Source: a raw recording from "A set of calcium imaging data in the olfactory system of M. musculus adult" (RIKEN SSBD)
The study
In vivo two-photon GCaMP imaging of sensory neurons, their axon terminals in glomeruli, and mitral/tufted cells in adult mice. The collection was made to compare activity during nasal airflow (natural breathing, artificial sniffing or continuous flow) and during odors at several dilutions.

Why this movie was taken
It is one odor trial of a series, octylamine 1:100 (dilution inferred from the file name), in a living tracheotomized mouse with artificial sniffing, one cycle per 0.6 s (inferred). GCaMP3 reports calcium in mitral/tufted cells (dendrites in glomeruli, inferred). Both panels show the same 509 x 509 µm field, 1.99 µm per pixel. Left: fluorescence in gray, lightly smoothed. Right: dF/F against the mean of 48-53 s, 4 µm blur: black no change, red +30%, yellow +80%, white +150% or more, blue -25%, cyan -50%. There are 88 frames, 0.429 s apart (3-frame running mean), from 39.9 to 77.3 s of an 81 s recording. Odor onset was not recorded; about 55 s is inferred from signal timing in sampled trials of this series. There is no motion or bleaching correction; sniffs are not resolved, and fast flicker or banding may be aliasing.

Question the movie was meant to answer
Does fluorescence change around the inferred odor time, and if so where, in which direction, and for how long?

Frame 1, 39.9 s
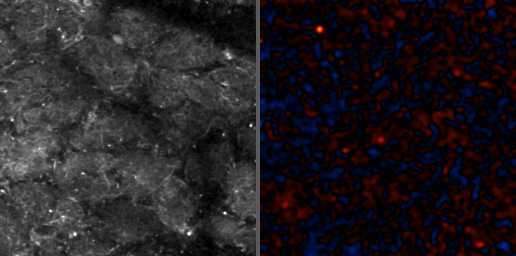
This is the glomerular layer of a living mouse's olfactory bulb, with mitral and tufted cells at rest before the inferred odor time. Their GCaMP3-filled apical dendrites branch into tufts that pack rounded glomeruli, seen here as pale, finely textured territories with thin processes crossing them. The darker gaps are probably periglomerular cell layers and blood vessels, which lack the reporter or block light.

It is known from other work that each glomerulus collects axons from sensory neurons expressing one odorant receptor. Those axons release glutamate onto the tufts, while local interneurons inhibit both axon terminals and dendrites. Excitation lets calcium into the dendrites and brightens GCaMP3; inhibition of ongoing firing can dim it. Artificial sniffing drives air through the nose, and airflow alone can excite some sensory neurons, so rest need not mean silence. The trial asks which glomeruli octylamine, an amine, will excite or suppress, and for how long.

For now, calcium sits near its baseline: small rises and falls are mixed across the field. The rounded lower-left glomerulus is about 5% high and the neuropil right of centre about 2% high, which may be spontaneous or airflow-driven activity but is barely above noise. One compact hotspot near the top is an extra bright spot beside fixed puncta that keep their baseline places, so tissue movement is an unlikely cause; it is far too small to be a glomerular response and may be a passing fluorescent particle.

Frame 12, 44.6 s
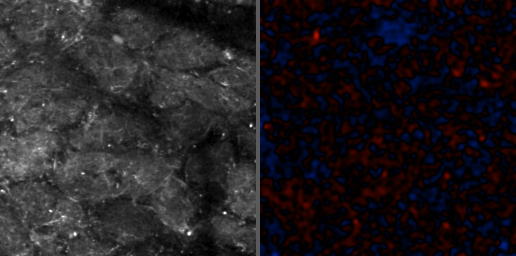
One glomerulus near the top of the field, beside the bright oval body, behaves as a unit before the inferred odor time. Near baseline in the previous frame, it falls about 7% below within about a second and a half, partly recovers between about 42.5 and 43.8 s, and is about 6% low again now. Its dimming fills a coherent, glomerulus-sized territory while neighbours show mostly mixed speckle, which suggests the tufts sharing this glomerulus vary together. Because the reference is its mean at 48-53 s, "low" may mean it is quieter now or becomes more active later; it does not by itself show inhibition.

The cause is probably fluctuating spontaneous or airflow-driven input, since mitral/tufted tufts within a glomerulus share sensory axons and local inhibition. The two dips come about three seconds apart, too slow for aliased 0.6 s sniffs, which would beat at about 1.5 s. The tissue texture does not shift, so lateral movement is not the cause; a small focus change confined to one glomerulus is unlikely.

Elsewhere, calcium stays within a few percent of baseline. The compact hotspot vanishes within a second, and a fainter, displaced streak appears near its place while the puncta beside it stay fixed. That fits a small mobile fluorescent object better than tissue movement or calcium entry.

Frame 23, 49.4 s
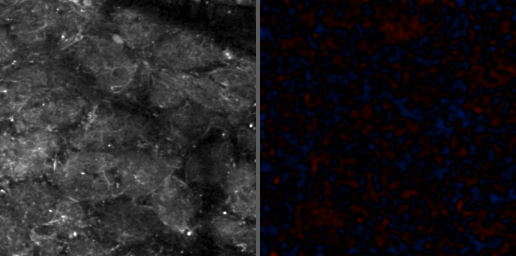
The mitral/tufted network is still at rest, and the glomerulus beside the bright oval body keeps changing as a unit. Its tufts return near baseline about a second after the last note, dip again by about 5-7% from about 46.3 to 48.5 s, then rise about 4% above baseline by 49.4 s. This low-to-high swing before the inferred odor time favors fluctuating shared input, spontaneous or airflow-driven, over lasting suppression. It is slower than the 1.5 s beat that aliased sniffs would give, and the tissue texture stays in register, so neither sniff aliasing nor lateral movement explains it well.

A lower-left glomerulus crossed by bright processes may vary similarly, dim by a few percent near 45.5 and 47 s and slightly raised now, but barely above noise. Broader dimming of 2-3% across several left-hand glomeruli at 47.6 s is gone within a second; spanning territories with presumably different receptor inputs, it could be common airflow drive.

The rest of the field stays near baseline. The latest frames look calmer partly because they fall inside the reference window, so this is not evidence that the circuit has quieted.

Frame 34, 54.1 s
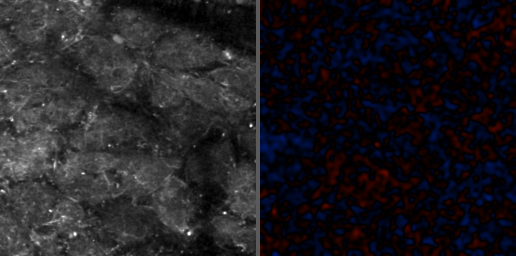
The bulb still looks to be at rest, with fluctuations of only a few percent passing through several glomeruli at different times rather than one shared odor response. The tufts above and beside the oval body stay about 4% raised to 50.2 s, then fade. The larger glomerulus on the oval body's other side goes from slightly high at 51.5 s to 2% low at 52.8-53.7 s. The brightly textured glomerulus at the left margin reverses from about 3% high at 52.8 s to 3% low at 54.1 s, while the elongated glomerulus beside it rises by 1-2%.

At the left margin these reversals are probably airflow-driven. Throughout the resting period its signal, and more weakly that of the rounded glomerulus below it, carries a rhythm of about 1.5 s, the beat expected when 0.6 s sniffs are sampled every 0.429 s. The averaging over three frames hides most of such a rhythm, so the true sniff-locked swing is larger. In other work about half of bulb glomeruli respond to airflow alone [PMC13116878]. Nothing persists as odor-driven excitation or suppression, and the reference window's end at 53 s makes late contrast look stronger without any change in physiology.

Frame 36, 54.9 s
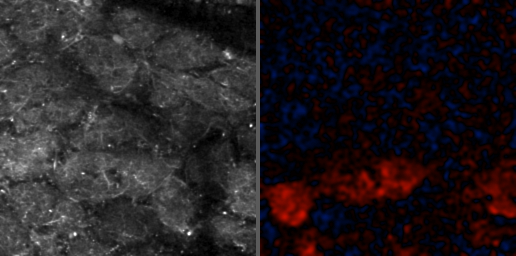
Odor-driven excitation has probably begun: within one frame, tufts in a few glomeruli take up calcium together while most of the field stays near baseline. At 54.5 s the rounded glomerulus at lower left is still at baseline; by 54.9 s it is up by about 15% across its whole territory. The elongated glomerulus beside it (up by about 10% in its right half), a glomerulus at the right margin and a small patch at the bottom edge also rise. Glomerulus-shaped increases this large did not occur earlier, and tissue movement would not fill these territories so evenly.

Octylamine probably activates the receptors whose axons feed these glomeruli, releasing glutamate onto mitral/tufted dendrites. The elongated glomerulus was already raised by 1-2%, so its first part may be background activity; its stronger right half could be a separate glomerulus. Because of the running mean, true onset may be one frame later. The slight dimming just right of the lower-left glomerulus is too weak to call inhibition.

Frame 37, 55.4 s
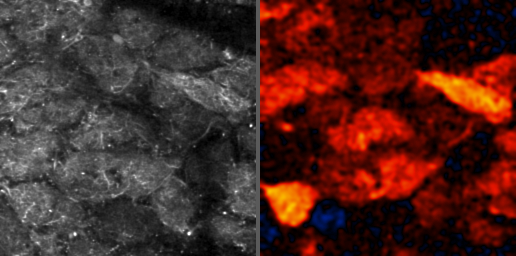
Octylamine now probably recruits many glomeruli, each to a different degree, confirming a patterned odor response. Within one frame, the tufts of the elongated glomerulus at upper right go from baseline to about 50% above it, and the lower-left glomerulus climbs to a similar level. Central, upper-left and right-margin glomeruli rise more moderately, by about 20-30%. The dark upper-right region stays near zero, and the fluorescence itself brightens inside fixed glomerular borders, so movement is an unlikely cause.

Lower left led upper right by about a frame, perhaps through differences in receptor sensitivity or input strength; sniff timing and averaging blur this lag. Calcium also rises along a curved process right of centre, probably a dendrite of an activated cell.

The dimming beside the lower-left glomerulus is now a coherent, glomerulus-sized drop, still small at about 5-7%. Local interneurons may be suppressing ongoing firing there, though lost sensory drive would look the same.

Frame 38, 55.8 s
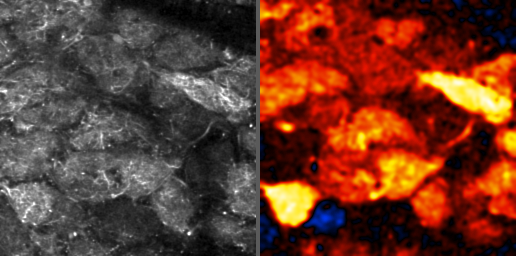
Octylamine excitation is still building, and glomeruli that lagged are now joining. The tufts of the upper-right and lower-left glomeruli climb to roughly double their resting fluorescence. The glomerulus above and beside the oval body and a rounded one at lower right go from weak signals to about 40% above baseline. Continued receptor drive could produce this climb, but GCaMP3's kinetics and the running mean would also stretch a faster rise.

The pattern stays selective: the brightly textured left-margin glomerulus remains near baseline, so resting brightness does not predict response. The right half of the lower central glomerulus outpaces its left half, supporting two separate units. Within the glomerulus above, a short process outshines its surroundings, probably a more strongly activated dendrite. The curved process also keeps brightening. Weak, diffuse increases elsewhere may include out-of-focus light.

The dimmed glomerulus stays low as its neighbour strengthens, consistent with lateral inhibition but not proving it.

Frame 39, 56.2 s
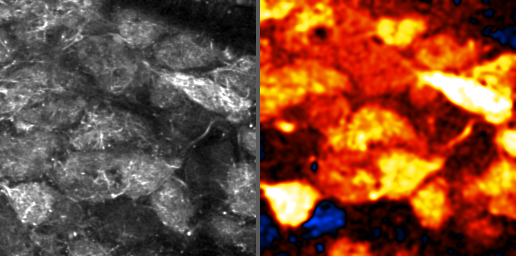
Octylamine excitation keeps spreading to slower glomeruli as the early ones approach the top of the display range. The tufts of a glomerulus between the top glomerulus and the elongated upper-right one go from about 15% above baseline to about 50% in one frame, more than a second after the first responders. Their signal fills a bordered territory with a weaker core, so it is not just stray light from the bright neighbour. Its receptor may be less sensitive and need more accumulated odor or another sniff; slower recruitment through local circuits is also possible.

The top glomerulus more than doubles its response, to about 80%, in two lobes that may be separate units or divided by a process or vessel. The elongated glomerulus passes 150% over nearly half of its area, so further calcium entry there would be hidden.

The left-margin glomerulus stays near baseline, and the dimmed one falls slightly further, to about 15% below, so its suppression is holding while excitation grows.

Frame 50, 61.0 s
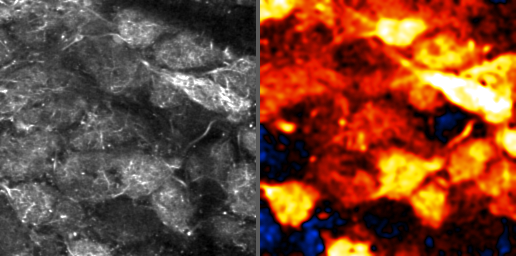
The octylamine response splits into different time courses, so inhibition and adaptation are probably reshaping the first wave of excitation. The elongated upper-right glomerulus stays above 150% in its core, while the top one peaks near 135% by about 58 s and only sags slightly. The large glomerulus beside the oval body falls from 30% to about 10% within two seconds, and the central and lower-left ones decline, perhaps as receptors adapt or interneurons curb their input.

Others are recruited late: the dim glomerulus below the curved process climbs slowly from about 10% to 60%.

Suppression also moves. Tufts between the elongated glomerulus and the curved process go from 10% above baseline to about 5-7% below by 59 s and stay low. Stray light from their bright neighbour could only mask this, so inhibition or lost drive is likely. The left-margin glomerulus dims by only about 2%. By contrast, the glomerulus that seemed stably suppressed recovers by 57.1 s, rises about 30%, then fades to baseline, perhaps delayed excitation overcoming inhibition, or rebound. A thin process beside the left-margin glomerulus brightens and fades with it, so it is probably a dendrite of a cell serving that glomerulus.

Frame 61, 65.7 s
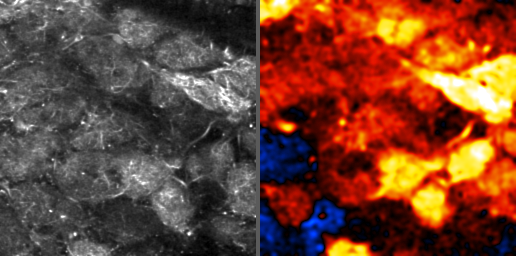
The octylamine response keeps diverging: some inputs are fading while others still build, so this is not yet a common return to rest. In the lower-left glomerulus, tuft calcium falls steadily from about 75% above baseline to 17%, and the upper right-margin glomerulus drops from over 120% to about 55%. Meanwhile the late glomerulus below the curved process climbs to roughly 100%, and the elongated one remains near 150% in its core. Odor offset alone would not easily produce these opposite trends; receptor adaptation or growing local inhibition in particular glomeruli is likelier. The late glomerulus and the right half of the lower central one ripple by several percent every 1.5 s or so, the beat expected of 0.6 s sniffs at this frame rate, so their drive is probably still renewed with each sniff.

Suppression has shifted again. The left-margin glomerulus goes from patchy dimming to a coherent drop of about 9%, and the one beside lower left falls from baseline to about 15% below. Its suppression deepens as its excited neighbour fades, which weakens the earlier lateral-inhibition link. Lost drive is a serious alternative: in other work, suppressed mitral/tufted calcium nearly always came with reduced glutamate input [PMC8059884]. Tufts between the elongated glomerulus and the curved process recover to near baseline.

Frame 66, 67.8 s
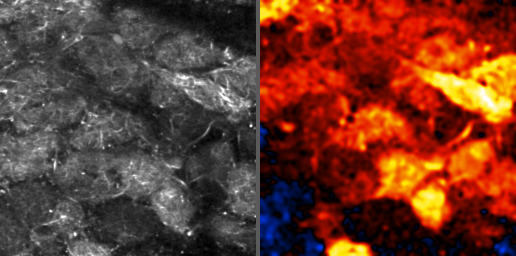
The network reorganizes abruptly, probably because odor drive is being withdrawn. Up to 67.0 s most glomeruli continue their earlier trends; between 67.0 and 67.8 s several change together, in opposite directions. Tufts in the left-margin glomerulus recover from about 9% below baseline to 4% above, and those beside lower left from about 17% below to 13% above. The late glomerulus below the curved process falls from about 105-110% to 50%, and the top one, already fading, drops to about 30%.

Suppression and excitation ending together across separate units fit odor offset better than adaptation in each. Two sibling octylamine trials reorganize within a frame or so of the same moment, which ties the change to the stimulus schedule although offset was not recorded. The return is not uniform. Lower-left tufts, which had been declining for ten seconds, pass through baseline to about 4% below. The central glomerulus rises to about 45%, perhaps released from inhibition, while the elongated one weakens to about 90%. The process beside the left-margin glomerulus brightens again together with the recovering glomerulus beside lower left, so it probably carries calcium from the same activated cell rather than marking a focus shift.

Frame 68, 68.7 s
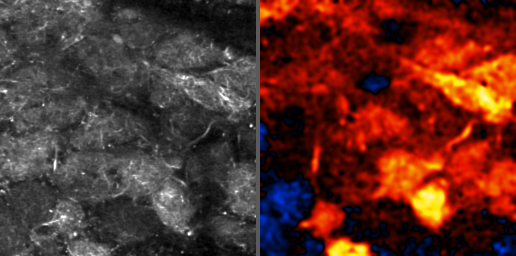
Excitation is now draining from much of the network, consistent with octylamine drive being withdrawn, though glomeruli still follow different courses. Over two frames, tuft calcium falls from about 45-50% above baseline to 25-30% in the central glomerulus and the late one below the curved process; the elongated one drops from about 90% to 60-65%, and the top one returns to baseline. The central rise was therefore brief, perhaps a short release from inhibition. GCaMP3's slow decay would stretch any faster drop in firing.

The formerly suppressed glomerulus beside lower left moves the opposite way, reaching about 30% above baseline by 68.3 s and holding. This looks like rebound or disinhibition, while its lower-left neighbour sinks to about 10% below. A compact patch in the large glomerulus beside the oval body also falls about 9% below baseline, possibly a small separate unit under inhibition. The lower-right rounded glomerulus holds and slightly gains, at about 85%, so offset is not uniform. The process beside the left-margin glomerulus keeps brightening in step with the rebounding glomerulus, as a dendrite filling with calcium would.

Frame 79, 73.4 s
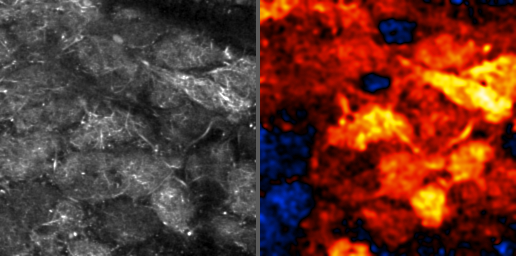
The bulb enters a second wave of activity instead of settling. Central tufts bottom out near 20-25% above baseline at about 69 s, then climb to roughly 65%, fastest before 71.7 s, with fine branches and a process leading away brightening too. The late glomerulus below the curved process regains about 55%, and the elongated one strengthens to nearly 80%. Tufts that barely responded earlier now join: the territory between the elongated glomerulus and the curved process rises from about 12% to 25%, and a dim glomerulus left of the lower-right rounded one from about 5% to 16-20%.

Suppression returns elsewhere: left-margin tufts turn coherently negative by 70.4 s, reaching about 6-8% below baseline, and part of the territory above and beside the oval body dims similarly. Lower-left tufts stay about 10% low, while the rebound in their neighbour fades from 30% to about 10%.

If odor has ended, this could be an offset response, with release from inhibition exciting some glomeruli; bulb interneurons that fire at odor offset are known from other work [PMC3578271]. Residual octylamine would also fit. The process beside the left-margin glomerulus dims in step with the fading rebound, so calcium, not focus, probably explains it.

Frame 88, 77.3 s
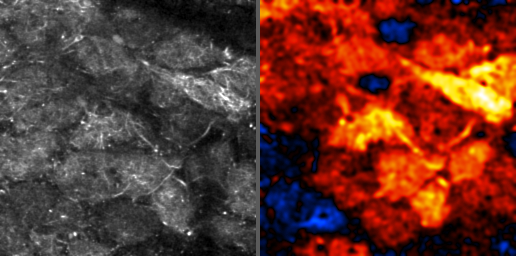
Mitral/tufted excitation has become a sustained plateau: about 22 s after the inferred onset, central tufts still hold near 65% above baseline and the elongated glomerulus near 85%. GCaMP3 itself decays within a second or so (rates of 1-5 per second are typical of such indicators [PMC4630588]), so calcium entry there is probably continuing, through lingering octylamine, persistent sensory drive or recurrent excitation. The late glomerulus below the curved process and the lower-right rounded one weaken modestly, and the bottom-edge one loses about half its signal.

Suppression migrates again. The glomerulus beside lower left loses its last rebound by about 75 s, turns coherently negative by 76.0 s and reaches about 15% below baseline, while left-margin and lower-left tufts recover partway. Delayed local inhibition or lost drive could explain this. Bright processes within the newly dim territory fade with it, as expected if they are its dendrites; the texture of neighbouring quiet tissue stays in register and equally sharp, so a focus shift is unlikely to be the main cause.

The movie thus ends with excitation and suppression still coexisting, glomerulus by glomerulus, with no common return to rest.

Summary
Each glomerulus pools sensory axons presumably carrying one odorant receptor. Their glutamate excites mitral/tufted tufts, while local interneurons restrain them, so GCaMP3 reports the balance of drive and inhibition. From 39.9 to 54.1 s the tufts stayed within a few percent of baseline; a weak rhythm in the left-margin and lower-left glomeruli matches the aliased sniff cycle, so airflow probably drives them already.

From 54.9 s, several glomeruli took up calcium within a frame. By 56.2 s many were excited: the elongated upper-right and lower-left glomeruli responded most, while the one beside lower left fell about 15%. Time courses then diverged. Lower-left tufts faded, the glomerulus below the curved process rose to about 100% by 65.7 s, and suppression moved between territories.

At 67.4-68.3 s opposite changes occurred together, probably at odor offset, which was not recorded. Central tufts strengthened again by 73.4 s, and two territories that had barely responded joined them. At 77.3 s the elongated glomerulus was still near 85%, the top and lower-left glomeruli had passed from excitation to slight suppression, and the upper right-margin one was back at baseline.

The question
Yes: fluorescence changes strongly around the inferred odor time, in both directions. Baseline frames (39.9, 54.1 s) lack any comparable pattern. Increases begin at 54.5-54.9 s and are widespread by 56.2 s, exceeding 150% in the core of the elongated glomerulus. Decreases are much smaller: about 15% beside lower left (56.2, 65.7 and 77.3 s), 9% at the left margin (about 65.7 s) and roughly 10% in the top and lower-left glomeruli late on. Because the detector offset is not subtracted, true percentages may be larger.

Durations range from about two seconds to more than 22 s; many changes outlast the movie. Two sibling octylamine trials of the same field start and reorganize within about a frame of this one, with closely similar maps, so the changes are tied to a stimulus lasting about 12-13 s. The tissue does not drift sideways. Without recorded valve times or a blank trial, attribution to octylamine itself remains probable.

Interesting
1. Some glomeruli switch sign. Lower left goes from about +125% at 56-57 s to -10% after 68 s, and does so in both sibling trials too; the top glomerulus goes from about +135% to -10% here, less clearly in the siblings. Inhibition outlasting sensory drive could explain this, but so could lost input: in other work suppressed mitral/tufted calcium nearly always came with reduced glutamate [PMC8059884]. Imaging axon terminals and tufts together, with and without GABA blockers, would separate them.

2. The glomerulus below the curved process joins late and remains active at 77.3 s. Low receptor sensitivity, slow odor arrival or circuit recruitment could delay it; slowly building glutamate input is known in weakly responsive glomeruli [PMC8059884]. The delay recurs in both sibling trials, so I am confident of it, less so of its mechanism. Dilution series with measured odor delivery, plus sensory-axon imaging, would test this.

3. Within the large glomerulus beside the oval body, a compact patch is excited during the inferred odor, then falls about 9% below baseline from 68.7 s while its surroundings stay raised. It does the same in the sibling trials and matches a rounded texture in the fluorescence, so it is probably a separate small glomerulus; a differently inhibited subset of tufts is possible. Confidence is moderate. Volumetric imaging and other odors would distinguish them.

